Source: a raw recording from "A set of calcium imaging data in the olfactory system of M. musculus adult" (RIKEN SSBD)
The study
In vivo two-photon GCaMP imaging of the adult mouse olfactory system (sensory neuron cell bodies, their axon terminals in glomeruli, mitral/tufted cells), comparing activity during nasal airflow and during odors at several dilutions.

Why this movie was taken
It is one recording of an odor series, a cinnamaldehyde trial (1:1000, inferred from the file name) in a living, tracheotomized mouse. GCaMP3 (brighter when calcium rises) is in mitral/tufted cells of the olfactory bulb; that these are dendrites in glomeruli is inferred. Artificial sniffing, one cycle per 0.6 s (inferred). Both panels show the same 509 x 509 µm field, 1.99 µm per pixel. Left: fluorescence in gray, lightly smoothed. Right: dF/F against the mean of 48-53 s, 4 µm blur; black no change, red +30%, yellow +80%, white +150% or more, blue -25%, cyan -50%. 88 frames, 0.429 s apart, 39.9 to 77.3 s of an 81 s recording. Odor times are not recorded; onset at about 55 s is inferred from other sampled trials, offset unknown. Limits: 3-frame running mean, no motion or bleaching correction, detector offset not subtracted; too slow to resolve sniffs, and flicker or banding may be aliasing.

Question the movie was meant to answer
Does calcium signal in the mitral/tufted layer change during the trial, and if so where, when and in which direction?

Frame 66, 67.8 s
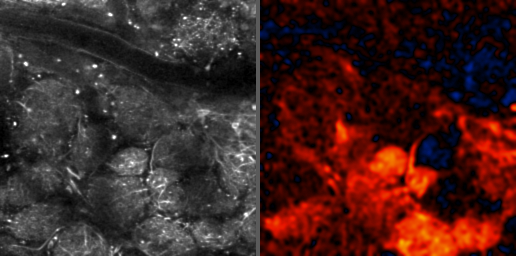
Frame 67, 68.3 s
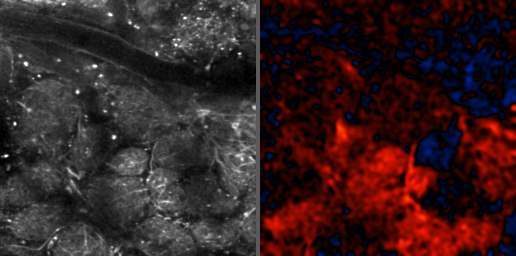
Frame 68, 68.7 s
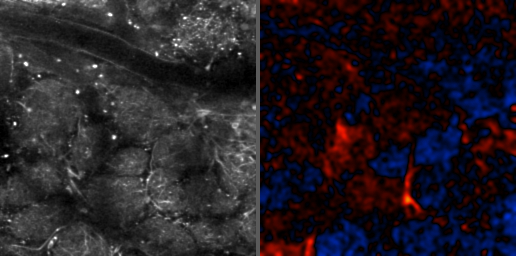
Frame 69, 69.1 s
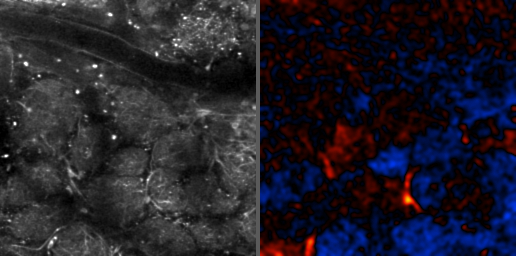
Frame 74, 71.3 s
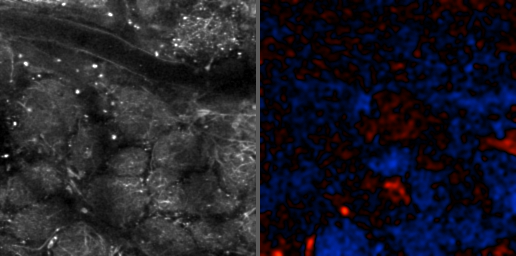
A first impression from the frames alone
A forked process turns on as odor excitation collapses, and its activity contracts toward the fork. Seen: the process brightens from 68.3 s while adjacent tufts fall to or below reference. At 68.7 s the long arm is active. By 69.1-69.6 s the upper arm has faded while the fork point brightens to its peak, and little remains by 70.9-71.3 s. Established: slow clearance cannot raise calcium. Inference: the fork may be a tufted-cell body or dendritic branch point firing at offset through disinhibition or rebound. The notes report the same event in a second trial, which argues against chance.

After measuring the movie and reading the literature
A smell-activated cell flares again when odor stops
In a living mouse's smell center, one small round body that was already active during an odor showed a second calcium rise lasting 2 to 3 seconds as its neighbors' signal collapsed, in both of two recorded trials.

Three decisive tests cannot be run: there is no variation of odor duration, no flow-only control and no z-stack. What follows is one body, one odor, two trials.

When the cinnamaldehyde response collapses, most of this field of olfactory bulb darkens together. One small structure does the opposite. Where two thin processes meet, between the triangular and large glomeruli, calcium falls to +62%, rises to +126% by 69.5 s and is gone about 3 s later. The second trial repeats it: +73% to about +117%. Only 2 and 4 of 2,989 random patches rise as much, and the tissue ringing the body does not rise at all. Image shift is tiny, and averaging a falling signal cannot make it rise.

Four parts of the first reading change. First, the fork point does not switch on from silence. It is a round body 8-10 um wide that is already active during odor, slower to start than the glomeruli; position and pixel pattern match in both phases. The flare is its second rise. Second, the long upper arm does not take part: it decays with the glomeruli in both trials. Third, the lower and right arms clearly outlast the glomeruli, but their brightening is secure only after flanking tissue is subtracted; raw, they hold level within ripple. Fourth, the arms do fade before the body, by 0.7-1.6 s in both trials, but this needs no travelling signal. The body is also late at odor onset, suggesting a generally sluggish signal. Published soma-dendrite clearance differences are too small to explain the lag alone, so this remains open.

The best explanation is a juxtaglomerular neuron, probably tufted because of the label, that responds during odor and again at its end. Release from inhibition is plausible but untested; rebound from suppression is not shown, since the body was never pushed below baseline. The event came about 0.6 s earlier in the trial where the glomeruli collapsed 0.66 s earlier, a hint of locking to offset close to the time resolution. Two overlapping cells, or a flow change at valve closing, remain possible. Two other spots also rose after offset in both trials but were active before odor.

Offset responses are known. PMC3578271 reports juxtaglomerular OFF cells whose latency tracks odor duration, and rebound after inhibition. PMC13066794 finds nearly exclusive ON and OFF ensembles in mitral/tufted glomeruli. What is left is modest: a single body active in both phases. The presumed source paper could not be opened, so whether it notes this is unknown.

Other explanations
1. Slow clearance only: rejected for the body, which rises 64 and 44 points after a trough. NOT fully rejected for the arms, whose raw signal only holds level.
2. Focus or lateral movement, about 4%: shifts tiny; none of five nearby bright structures rises with it, though two of these follow the odor, one is 12-16% saturated, and none is a perfect depth control.
3. Neuropil contamination making the rise, about 3%: the ring around the body never rises at offset (0.00 in 2 of 2). It could inflate the odor-time signal.
4. Two overlapping cells, one ON and one OFF, about 15%: not resolvable without a z-stack; same centroid and pattern argue against it.
5. Flow change at valve closing rather than odor removal, about 15%: no flow or stimulus trace.
6. Averaging or sniff aliasing, about 2%: see tried_and_rejected.
7. Chance spontaneous event, about 3%: 2 of 2 aligned, none of this size in either movie outside odor. But two other spots, active before odor, also rise after offset in 2 of 2, so such increases are not unique to this body.

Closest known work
Nearest: PMC3578271 (opened, passages): two-photon imaging of mouse juxtaglomerular cells in vivo; 3% of responders are OFF cells, transient at offset, latency tracking three odor durations; 4 of 7 odor-inhibited cells rebound. Same: location, timing. Differs: dyes; no cell active both during odor and again at offset in the passages read. 
PMC13066794 (opened, passages): mouse mitral/tufted glomeruli; ON and OFF ensembles nearly mutually exclusive; release from inhibition suggested. Differs: glomerular level, long-lasting. 
PMC6397952 (opened, passages): mitral/tufted spiking to concentration decrements. 
PMC4672005, PMC8059884, PMC4219419 (opened by keyword): no matching passage. 
PMC6664352 (opened, passages): soma versus dendrite calcium time courses, cortex. 
Left as new: one ON-then-OFF body with earlier-fading arms, 1 body in 2 trials.

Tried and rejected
Averaging: a 3-frame mean of a steadily falling signal also falls, so it cannot create the body's rise (mathematics); regularized inversion keeps trough and peak (56 to 135%; 68 to 124%). It does blur times by about a frame. Display excerpting: measured from the gray panel after inverting its gamma, with detector offset not subtracted, so percentages are approximate but the direction is not. Frame 88 ends the excerpt after the event. Saturation: body at most about half scale (inference).
Against my reading: arms show no raw rise beyond ripple; the fork's pre-odor fluctuations reach 0.15/0.10; of three compact spots rising in both trials at strict threshold, only the fork was quiet before odor: (84,210) reached +68%/+54% and (50,243) +26%/+12% beforehand. A patch in the large glomerulus rises and stays at +40-50% but was unsteady earlier. Published clearance values are too fast to explain the arm-body lag alone. Activity spreading along the upper arm: rejected.

